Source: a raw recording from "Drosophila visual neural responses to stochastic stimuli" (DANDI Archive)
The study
The authors alter ion channel expression in single cell types of the Drosophila motion-detection circuit and ask how the timing of excitatory and inhibitory inputs relates to the speed tuning of the direction-selective neurons T4 (light edges) and T5 (dark edges). T4 receives excitation from Mi1 and Tm3 and inhibition from Mi4 and CT1.

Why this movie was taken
It is one of many recordings from control and manipulated flies. This living female is, going by its label (T4T5_GC6f_Mi1), a genetic control: Mi1 driver, no manipulation. Two-photon imaging (930 nm) of the optic lobe; T4 and T5 express GCaMP6f, brighter when calcium rises. Left: fluorescence, fixed contrast. Right: dF/F against each pixel's 25th percentile in this clip, lightly smoothed, dim pixels damped, black -42.3% to white +439.4%. The clip covers 0 to 59.69 s of a longer recording, 195 frames about 0.31 s apart, each averaging 4 raw frames (times assume 13 Hz; the series header says 3 Hz), so faster changes are blurred. Visual stimuli were used in the session, but what was shown and when is not stored. Stripes or uniform flicker are probably stray stimulus light. Stored frames appear already motion-corrected, which can leave black margins and jumps. Scale not recorded; orientation may be rotated or mirrored. The clip was not chosen for its content and may be uneventful.

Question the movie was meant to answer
In a control fly, does calcium in T4 and T5 neurons change during the session, and if so where, when and for how long?

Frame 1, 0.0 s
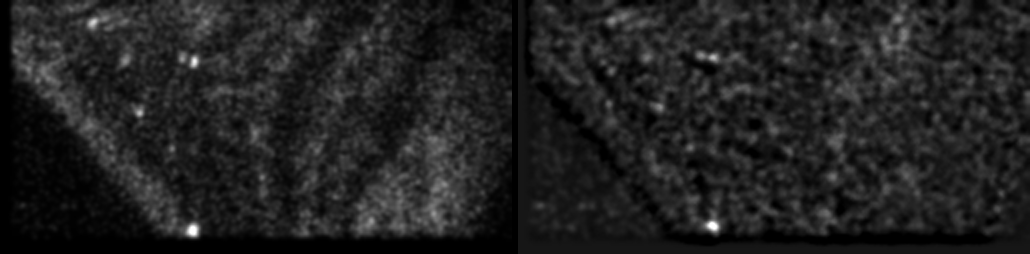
T4 and T5 neurons compute the direction of visual motion: each T4 cell compares light-edge signals from neighbouring points in its medulla dendrites, while each T5 does the same for dark edges in the lobula. From other work, Mi1 and Tm3 supply T4's fast excitation and Mi4 and CT1 its inhibition, offset in space, so the relative timing of these inputs helps set which speeds drive the cell. T4 and T5 axons then sort by preferred direction into four lobula plate layers. GCaMP6f reports the calcium that enters when these cells depolarise; this control fly supplies the unmanipulated reference for changes in channel expression.

At the start the population looks close to rest. Resting GCaMP outlines diffuse, oblique bands of neuropil, probably layers of T4/T5 arbors, though I cannot assign them to medulla, lobula or lobula plate from one frame. Their dF/F is only fine speckle, in the close-up too, with no band or column clearly raised, so photon noise explains most of it. A few compact spots are brighter, and the strongest, at the tissue margin, stands above its own baseline. It could be an active neurite, but tissue shifting at the edge of the field could produce the same signal.

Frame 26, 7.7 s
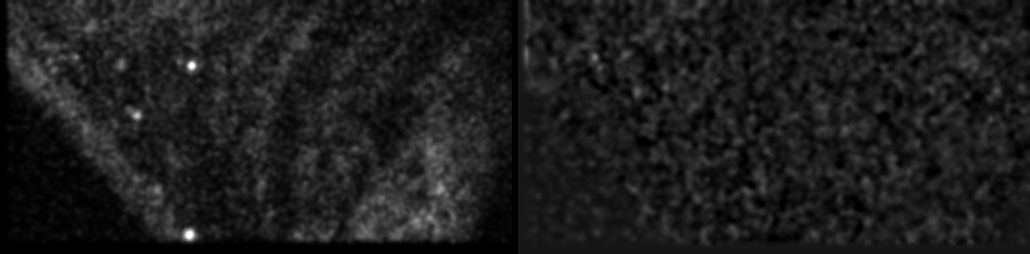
T4 and T5 stay near their calcium baseline through these eight seconds, with no band or column of arbors showing a sustained rise, as expected if no effective motion reached them. Fluorescence over the bands slides down by about 13% between the first second and 5 to 8 s, while the brightest tissue loses only about 4% and the darkness outside the tissue stays level. That uneven fall is not a change in stray light; bleaching, a slow depth drift or calcium still clearing from earlier activity could each contribute.

The bright spot at the tissue margin now looks less like an active neurite: it stays bright in GCaMP fluorescence, yet its dF/F is gone by 0.3 s, as soon as the tissue has shifted back by about its own width. Displacement therefore explains my earlier signal better.

The one local change is in thin oblique processes near the field's edge. They are raised from 0.3 s, strongest in the first two seconds, and fade gradually to baseline by about 5 to 6 s. Neighbouring compact spots hold their places, so lingering calcium in a few neurites is possible, but fibres drifting slowly out of the focal plane fit the gradual loss at least as well.

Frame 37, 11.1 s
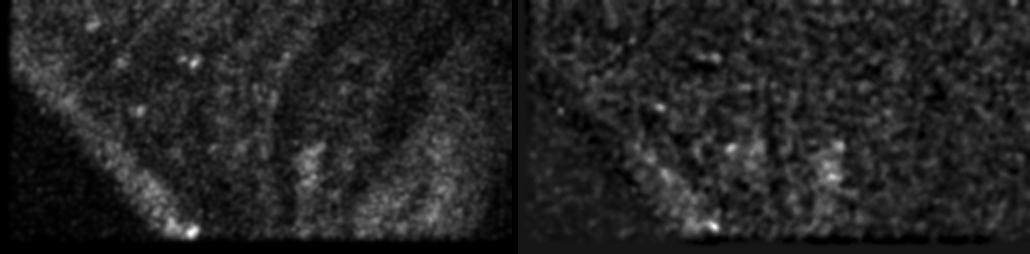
T4 and T5 now show their first convincing calcium rises, and the active arbors advance as if an edge were driving successive columns. Faint rises at 8.6 s, including a small elongated mid-field patch still clear at 8.9 s, are gone by 9.2 s. At 10.2 s two neighbouring patches light up together at the cut-off edge in both GCaMP fluorescence and dF/F. They stay there at 10.5 s, then both lie farther into the field at 10.8 s and farther still at 11.1 s, while the arbors behind them dim. The pair covers about a quarter of the field's height within a second.

The lobula plate, where T4 and T5 axons end, is known to hold topographic maps (PMC5047565), so paired patches moving in step probably mark one visual location in two layers. The dark area outside the tissue also begins to lighten after about 9 s, as stray light from a brightening screen would do, although the stimulus itself was not stored.

Tissue shifts slightly at 11.1 s and compact spots smear. The patches were already advancing while it was steady, so movement does not explain them. A rise at the near end of the tissue margin remains after allowing for the shift, but is still a single sample.

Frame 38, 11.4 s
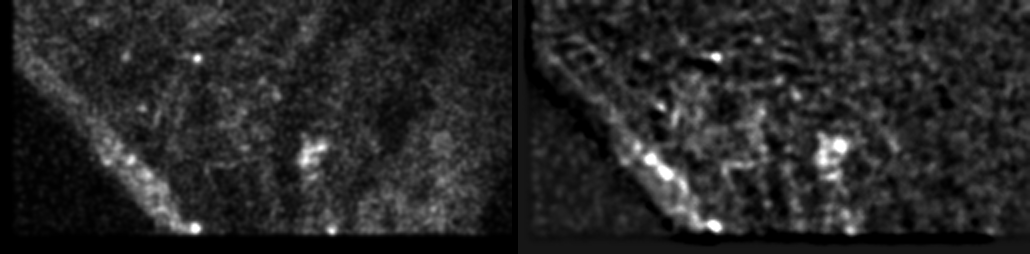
The T4/T5 arbors in the band patch brighten strongly and lie slightly farther along the band, so calcium is entering the next columns as the wave passes. The patch stands out in both GCaMP fluorescence and dF/F, and GCaMP6f's slow decay probably keeps the columns just behind it visible.

The tissue margin now lights up as a row of beaded swellings, beside a thin, bent neurite. The brain has moved: all compact spots shift together, which produces the dark rim along the margin in dF/F. Yet displacement alone cannot create the swellings, because they remain well above baseline when the shift is allowed for. Calcium entry into a layer of arbors along the margin is therefore likely, with a change of focal depth as the remaining alternative.

If so, the margin layer and the bands could be two ends of the same cells. T4 dendrites sit in the innermost medulla layer, M10, and T4 axons end in the lobula plate (PMC7069908). The margin is a candidate for M10, although this frame cannot prove it.

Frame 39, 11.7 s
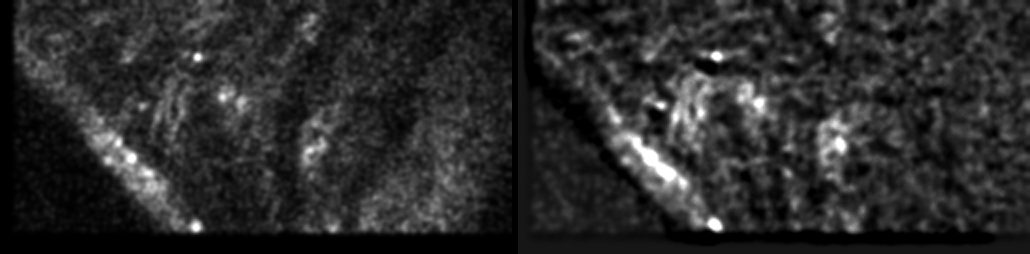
T4/T5 activity probably spreads into the neurites that link the margin layer to the bands. A bundle of thin, roughly parallel fibres between the two brightens in both GCaMP fluorescence and dF/F; only one faint streak of it was clear at 11.4 s. Two compact swellings appear on the band nearer the margin, and a second patch rises farther along the other band. The fibres resemble T4 axons running from the medulla toward the lobula plate, so calcium could be rising along whole cells, but I cannot trace a link.

The margin layer is brighter still, more than three times its baseline at the strongest point, and its most active part has moved the same way as the band patches. A focal-depth change would tend to reveal fibres without following the retinotopic order of the patches, so this shared advance favours activity.

The tissue remains offset from its usual position, with dark flanks beside bright spots in dF/F, and thin fibres are especially sensitive to depth, so focus may still add to their visibility. The original band patch persists, slightly dimmer and farther along, while the bent neurite fades as the wave passes it.

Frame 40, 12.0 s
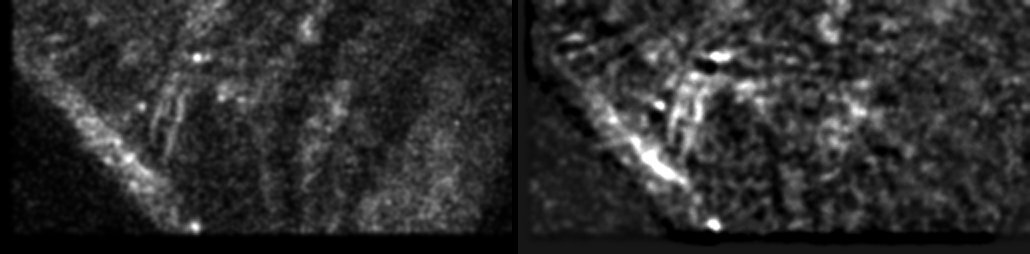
The T4/T5 arbors at the first band position now lose signal while columns farther along take over, as calcium clears behind an advancing response. The patch's bright core breaks into weaker spots, the two swellings nearer the margin dim, and a stronger spot is raised farther along the same band. Each place stays bright for only about 0.6 to 0.9 s, which suits a short depolarisation followed by calcium clearance and GCaMP6f's slower decay.

The active part of the margin layer moves in the same direction and begins to fade at its near end. The parallel fibres reach their peak and separate into sharper lines just as the patches level with them are active. That timing suits calcium travelling through axons or connecting neurites of the cells being driven; fibres merely held in focus would have no reason to peak in step.

The dark flanks persist because the tissue is still offset, near its greatest displacement. The images cannot exclude a depth change, but it now looks like an addition to the response and not its cause.

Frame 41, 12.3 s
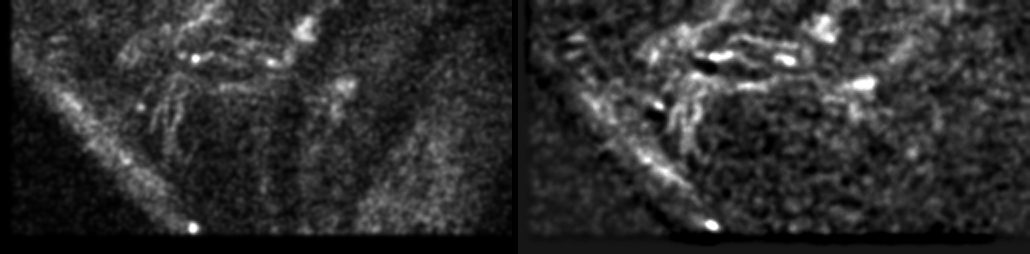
T4/T5 activity reaches the neurites that cross between the parallel-fibre bundle and the bands, probably the next cells in the sequence. Within one sample several thin fibres appear in both GCaMP fluorescence and dF/F, running toward the bands, with a bright swelling on one of them. One compact patch forms on the band where they point and the spot farther along strengthens. The fibres could be T4 axons feeding those active arbors, with calcium raised along whole cells, but I cannot trace continuity.

The margin layer dims at its near end while a part farther along stays raised, and the older parallel fibres soften. Margin, fibres and band patches thus shift in the same direction, with new structures lighting ahead and earlier ones fading behind. This order is what a retinotopic wave predicts.

The tissue is already moving back toward its usual position, so some fibres may have crossed the focal plane as well. Most tissue away from this advancing front stays quiet, and the brightest tissue shows no patches of its own; it could be cell bodies instead of arbors.

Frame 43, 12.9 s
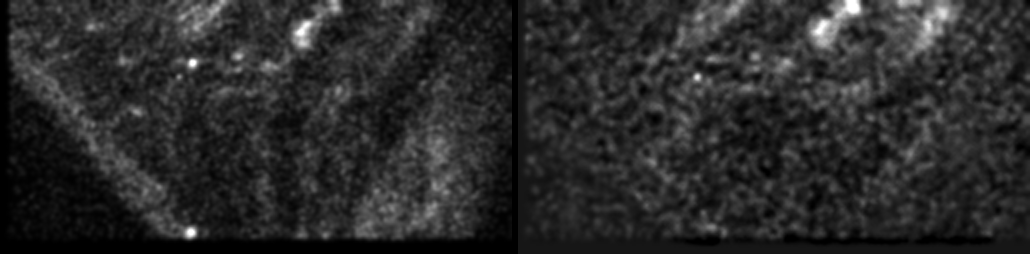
The T4/T5 response reaches the arbors near the far cut-off edge as the tissue returns close to its usual position. One compact patch, brighter by 12.9 s and joined by a second spot toward the edge, marks the leading columns. A more diffuse patch on neighbouring neuropil strengthens over the same two samples and advances with it, perhaps another layer viewing the same place.

Behind this front the mid-field patches, the crossing fibres and the margin layer fade together. Their loss coincides with the tissue's return, so a change of depth could contribute, but the bright patches simply continue the advance that began at the opposite edge while the tissue was steady. A moving edge driving successive columns therefore explains the whole sequence better than displacement, with the brain movement of about two seconds overlapping it.

Most of the remaining dF/F is back to speckle, so the active population is at each moment a narrow strip of columns. Stray light outside the tissue is still rising, as if the screen were filling with brightness.

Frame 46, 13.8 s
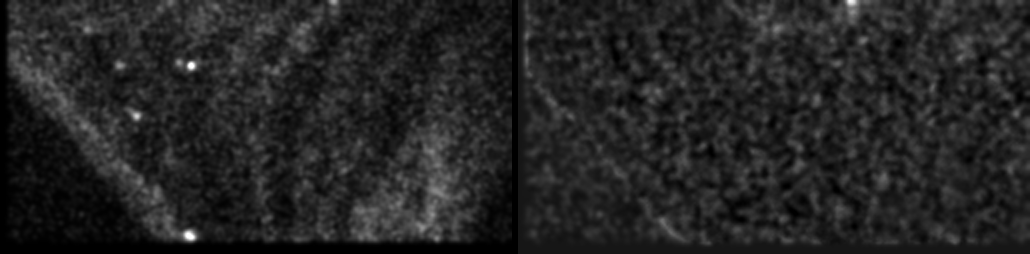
The last T4/T5 arbors in the sequence lose their calcium signal near the cut-off edge, as expected when a brief depolarisation ends and calcium is cleared. The compact patch dims by 13.2 s and is near baseline in dF/F by 13.8 s, and the diffuse patch fades over the same samples. The second spot, at the very edge, stays strong through 13.5 s and is only a small remnant at 13.8 s, as expected if its columns were reached last.

The response crossed the field in about 3.6 s. Over that time light outside the tissue roughly doubled and it is now level, so a bright edge probably swept the screen, which would make T4, the light-edge cell, the likelier source. T4 dendrites lie in medulla layer M10 (PMC7069908), so activity in the margin layer during this sweep supports calling it M10, though the stimulus is inferred.

Steady reference spots strengthen the calcium reading: they drift only slightly, away from the cut-off edge, so the edge spot did not slide out of view. Decay over about 0.6 to 0.9 s also suits GCaMP6f.

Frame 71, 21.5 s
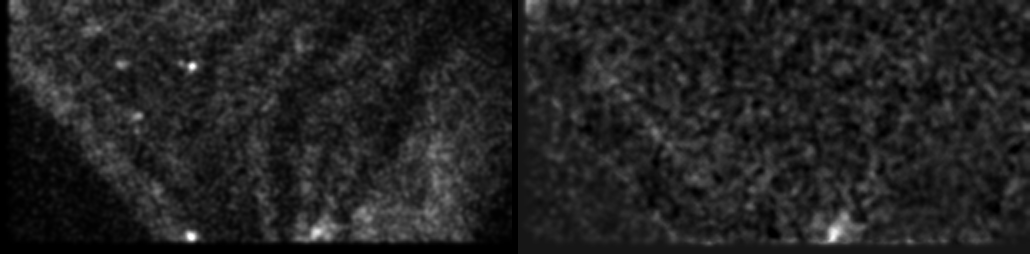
T4 and T5 fall back to rest for roughly seven seconds, then a small group of arbors brightens in a new place. The last remnant of the earlier edge response is gone by 15.1 s, completing its decay, and through 20.3 s dF/F is mostly speckle with no band or column clearly raised. The area outside the tissue stays lighter than at the start, so steady brightness on the screen, without a moving edge, probably does not drive these cells.

At 20.9 s a compact patch appears faintly at the opposite cut-off edge, beside the brightest tissue; it is strong by 21.2 s and holds at 21.5 s in both GCaMP fluorescence and dF/F. Calcium has probably entered a few neighbouring columns. The nearby bright margin spot hardly moves, which argues against sideways displacement, and the patch reaches farther inward than the thin edge line left by motion correction.

Outside light has just begun to fall, so the screen may be starting to darken. The margin softens, one compact spot dims and a far corner rises in dF/F, so a small depth change accompanies the response.

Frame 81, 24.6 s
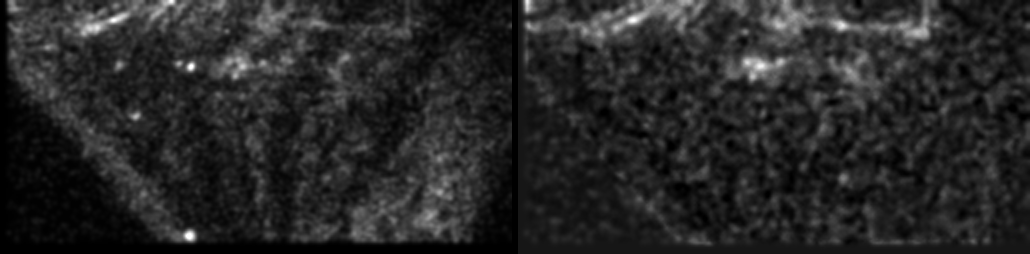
The T4/T5 arbors at the cut-off edge complete a brief response, then activity crosses other columns, as if a stimulus were passing over their retinotopic map. The edge patch stays strong at 22.2 s, is weak by 22.5 s and gone by 22.8 s. Decay within roughly 1.5 s beside a steady bright spot makes calcium entry the likelier cause.

From 23.1 s faint, roughly paired patches rise in mid-field neuropil and are clear by 23.7 s. Raised arbors then lie progressively farther toward the opposite edge at 24.0 and 24.6 s, while those behind dim; the pairs perhaps mark two layers. Outside light falls steadily over these samples, so a dark edge is probably crossing and T5 is the likelier source. The margin layer, which would be quiet if it holds T4 dendrites, stays near baseline even though the bands respond.

The oblique fibres near the far edge emerge by 22.2 s and strengthen through 24.6 s, so sustained calcium or changing depth could explain them. The straight, right-angled line in dF/F at 24.6 s is also faint in GCaMP fluorescence; it may be partly a thin neurite and partly a motion-correction seam, and I discount it.

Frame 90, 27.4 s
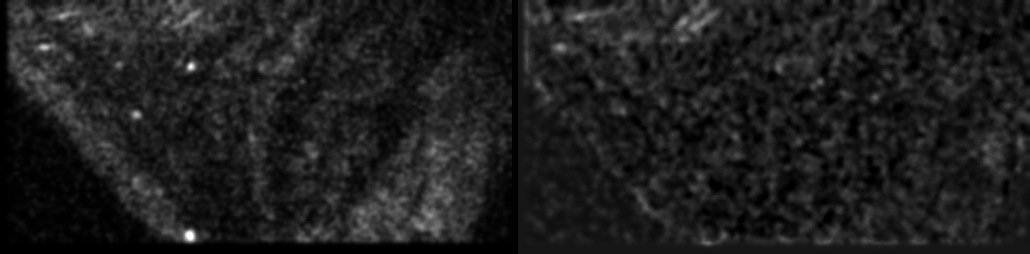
The active T4/T5 columns finish their sequence at the cut-off edge and return to rest, as expected once a moving edge has passed. The mid-field patch has largely faded by 25.2 s, while arbors farther toward that edge are raised around a compact bright spot. That spot holds its place, dims through 25.8 s, and leaves only a few weak spots at 26.5 s; by 27.1 s this neuropil is near baseline. Nearby reference spots stay almost fixed, so brief calcium entry followed by clearance explains the decay better than sideways displacement. The light outside the tissue reaches its lowest level at about 25 s, as the last columns respond, and then stays there. A dark edge finishing its path across the screen, driving T5, is therefore likely, though the stimulus is still inferred from stray light.

The oblique fibres near the edge follow a different course. They dim more slowly, break into separate streaks, and are still raised at 27.4 s, while a swelling close to the margin sharpens. Slowly changing depth probably explains much of this, although prolonged calcium in some neurites is possible.

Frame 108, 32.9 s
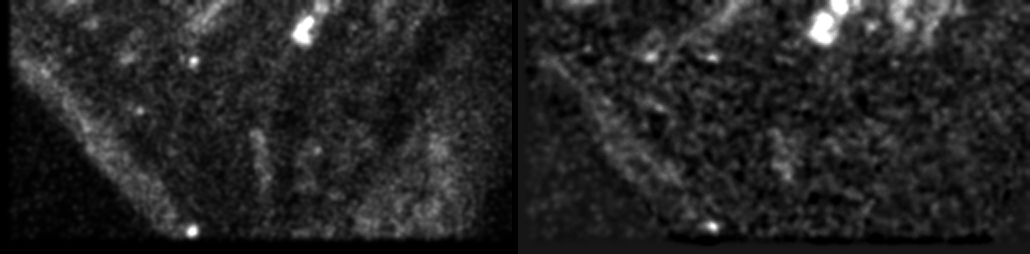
T4 and T5 stay near rest for about five seconds, then arbors in two places rise, very strongly at the cut-off edge. At 32.3 s an elongated mid-field patch appears on one band, with a faint partner nearer the brightest tissue, while weak signal shows at the edge. At 32.6 s two edge patches are already strong, and by 32.9 s a compact, two-lobed patch reaches the bright end of the dF/F scale with a more diffuse one beside it. Large calcium influx in a few neighbouring columns, perhaps paired layers seeing the same edge, is the likeliest cause.

These rises began while reference spots were fixed, so movement did not produce them. Only at 32.9 s do the spots shift together, slightly toward that edge, which would carry arbors out of view there. The margin and an oblique streak rise with the shift and are less certain.

Light outside the tissue starts to increase again at about 32 s, suggesting another bright edge. The oblique fibres near the edge remained visible throughout the quiet period, which favours slow depth drift over a stimulus-locked response there.

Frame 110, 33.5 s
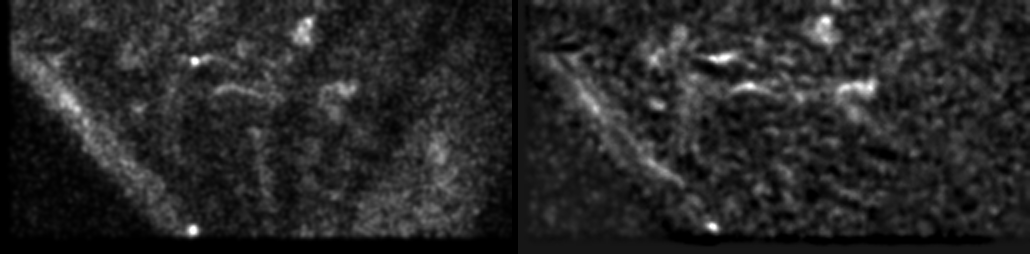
The edge T4/T5 arbors lose calcium signal quickly while columns farther into the field become active, so the response is moving inward from the edge. The two-lobed patch still reaches the bright end of dF/F at 33.2 s, then is much weaker at 33.5 s, and its diffuse neighbour has largely faded. By 33.5 s a new arbor patch is raised farther along the band. That suits a brief influx followed by clearance, with the next columns depolarising.

Thin neurites emerge across the mid-field, faint at 33.2 s and clear at 33.5 s, one ending near the new patch and another beside the compact bright spot. They are probably axons of the cells now responding, since they light at the level the front has just reached. The margin layer brightens too, strongest toward the end the response is coming from, as T4 dendrites in M10 would.

The tissue is offset by about half as much again as the width of a compact spot at most, leaving dark flanks beside bright spots. Margin and neurites stay raised when that shift is allowed for, but a change in depth could still add to them.

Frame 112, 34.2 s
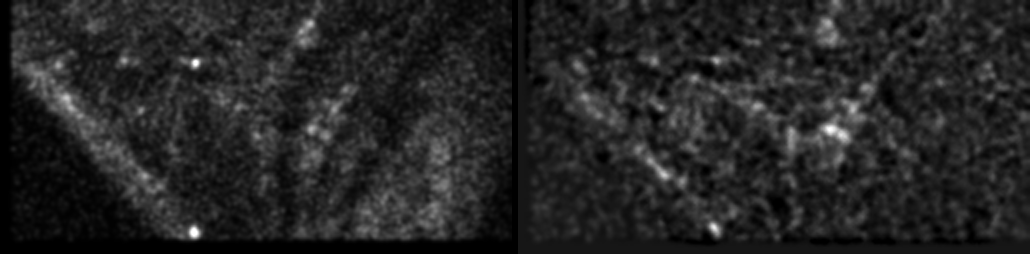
Calcium activity continues along the T4/T5 band, with arbors farther from the edge rising as those behind them fade. The arbor patch lies along the band as separate spots at 33.8 s, and by 34.2 s its strongest part is farther along, away from the edge response. Reference spots barely move between these samples, so sideways displacement explains this poorly, and successive columns depolarising is the better reading.

The crossing mid-field fibres fade by 33.8 s, and a faint bundle of roughly parallel fibres, farther from the edge, is raised instead before weakening at 34.2 s. The margin layer shows a second active stretch farther from the edge as well. These changes follow the front's direction and suggest that dendrites, axons and terminals of the same cells are being driven, though continuity cannot be traced.

The tissue has moved part of the way back, so some fibre loss may reflect depth. The edge patch keeps dimming in place yet is still raised, consistent with GCaMP6f's slower decay. Light outside the tissue goes on rising.

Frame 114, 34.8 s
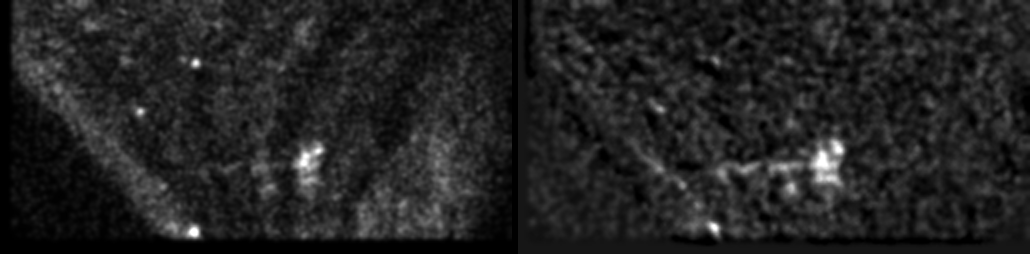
A small group of T4/T5 arbors, perhaps only one or a few cells, now appears strongly active as the response moves farther along the band. The scattered spots give way to a compact patch by 34.5 s, farther from the edge response, and by 34.8 s it reaches the bright end of dF/F. A thin neurite running in from the margin side is visible with swellings at 34.5 s and appears to reach the patch at 34.8 s. Raised signal in both suggests calcium entering arbors and the process connecting them, as when a cell depolarises, though I cannot prove continuity.

A neurite at much the same level appeared at 11.4 s, when the tissue was displaced about twice as far. Its return at a different offset, again beside an active patch at that level, favours activity over a particular focal depth. The tissue is still a little out of place, so depth may add some contrast, but most of it is back to speckle.

The edge patch is nearly at baseline by 34.8 s, completing about two seconds of decay, and the steady shift away from it suits a moving edge driving successive columns.

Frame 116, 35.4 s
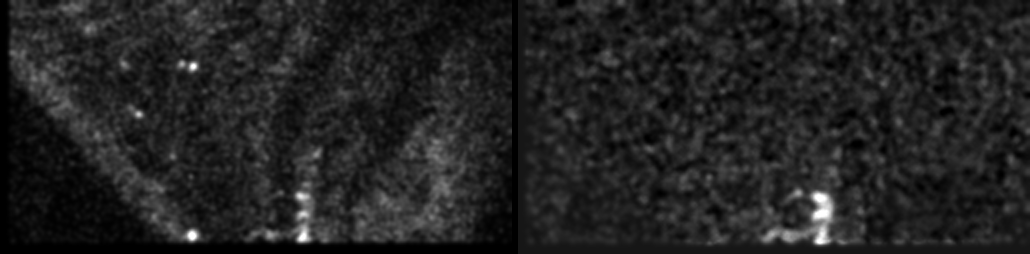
The T4/T5 band continues to light up in sequence, now in tissue back at its usual position, which is strong evidence for calcium entry. The patch at 34.8 s is losing its far side by 35.1 s, while a row of bright lobes extends beside it on the same band, farther from the earlier edge response. By 35.4 s the place of the first patch is nearly quiet, the lobes persist, and the signal reaches the opposite cut-off edge, joined by a short curved process and a second neurite along that edge. Neighbouring columns or cells therefore probably depolarised in turn, as a moving edge would produce, with clearance and GCaMP6f decay behind them.

Reference spots are within a fraction of their own width of their resting place, and dF/F elsewhere falls to speckle. The neurite seen at 34.8 s fades as the front leaves its level, as expected for an axon of the cells just driven, although the tissue's return could have helped remove it from view.

The whole passage, from the far edge to here, has taken about three seconds and runs opposite to the one that began at 10.2 s. Light outside the tissue has risen throughout, so a bright edge driving T4 remains likely.

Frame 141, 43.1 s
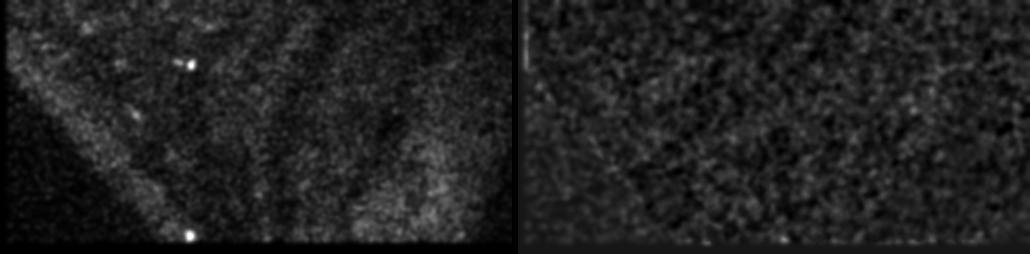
The last T4/T5 arbors to respond return to rest, giving a decay in steady tissue. The strong lobes and curved process on the band are near baseline in dF/F by 36.6 s, leaving a weak remnant at the cut-off edge that is gone by 37.8 s. The paired bright spot and the margin spot hold their places meanwhile. The end of depolarisation, with calcium clearance and GCaMP6f's decay, therefore explains the loss better than sideways movement, although a small depth change is not excluded.

No band or column is clearly raised from then to 43.1 s. Light outside the tissue levels off by about 36 s and stays roughly twice as high as at 30 s. The cells thus probably respond while brightness is moving across the screen and fall silent once it is uniform, as motion detectors should. One compact spot softens and thin lines come and go along the image borders, so slight drift continues without evoking apparent activity.

Strong activity began near 10.2, 21.2 and 32.6 s, roughly 11 s apart, and outside light rose, fell and rose with the three. A repeating stimulus of alternating bright and dark edges is the likeliest cause.

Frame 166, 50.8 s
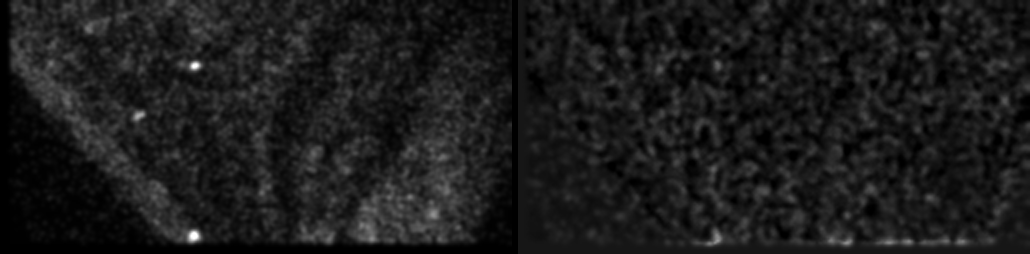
T4 and T5 respond again after nearly seven quiet seconds, in a sweep that crosses the field from one cut-off edge to the other. At 44.6 s arbors at the edge far from the brightest tissue begin to rise, and at 44.9 s a compact patch there is clear. Weak patches then lie progressively deeper at 45.5, 46.2 and 46.5 s, and an elongated patch on one band is raised at 47.1 to 47.4 s. From 47.7 s the opposite edge is active, joined from 48.6 s by a compact spot just inside it; all are gone by 50.5 s.

This runs opposite to the sequence that crossed the field at 23 to 25.5 s. Light outside the tissue falls by about half over the same seconds, so a dark edge moving the other way, driving T5, is the likeliest cause. The margin layer stays near baseline while the bands respond, as it would if it holds T4 dendrites.

A thin line beside the margin at 47.7 to 49 s is ambiguous: a neighbouring compact spot is lost as it sharpens and returns when it fades, suggesting a depth change. The line along the image border is probably a motion-correction seam.

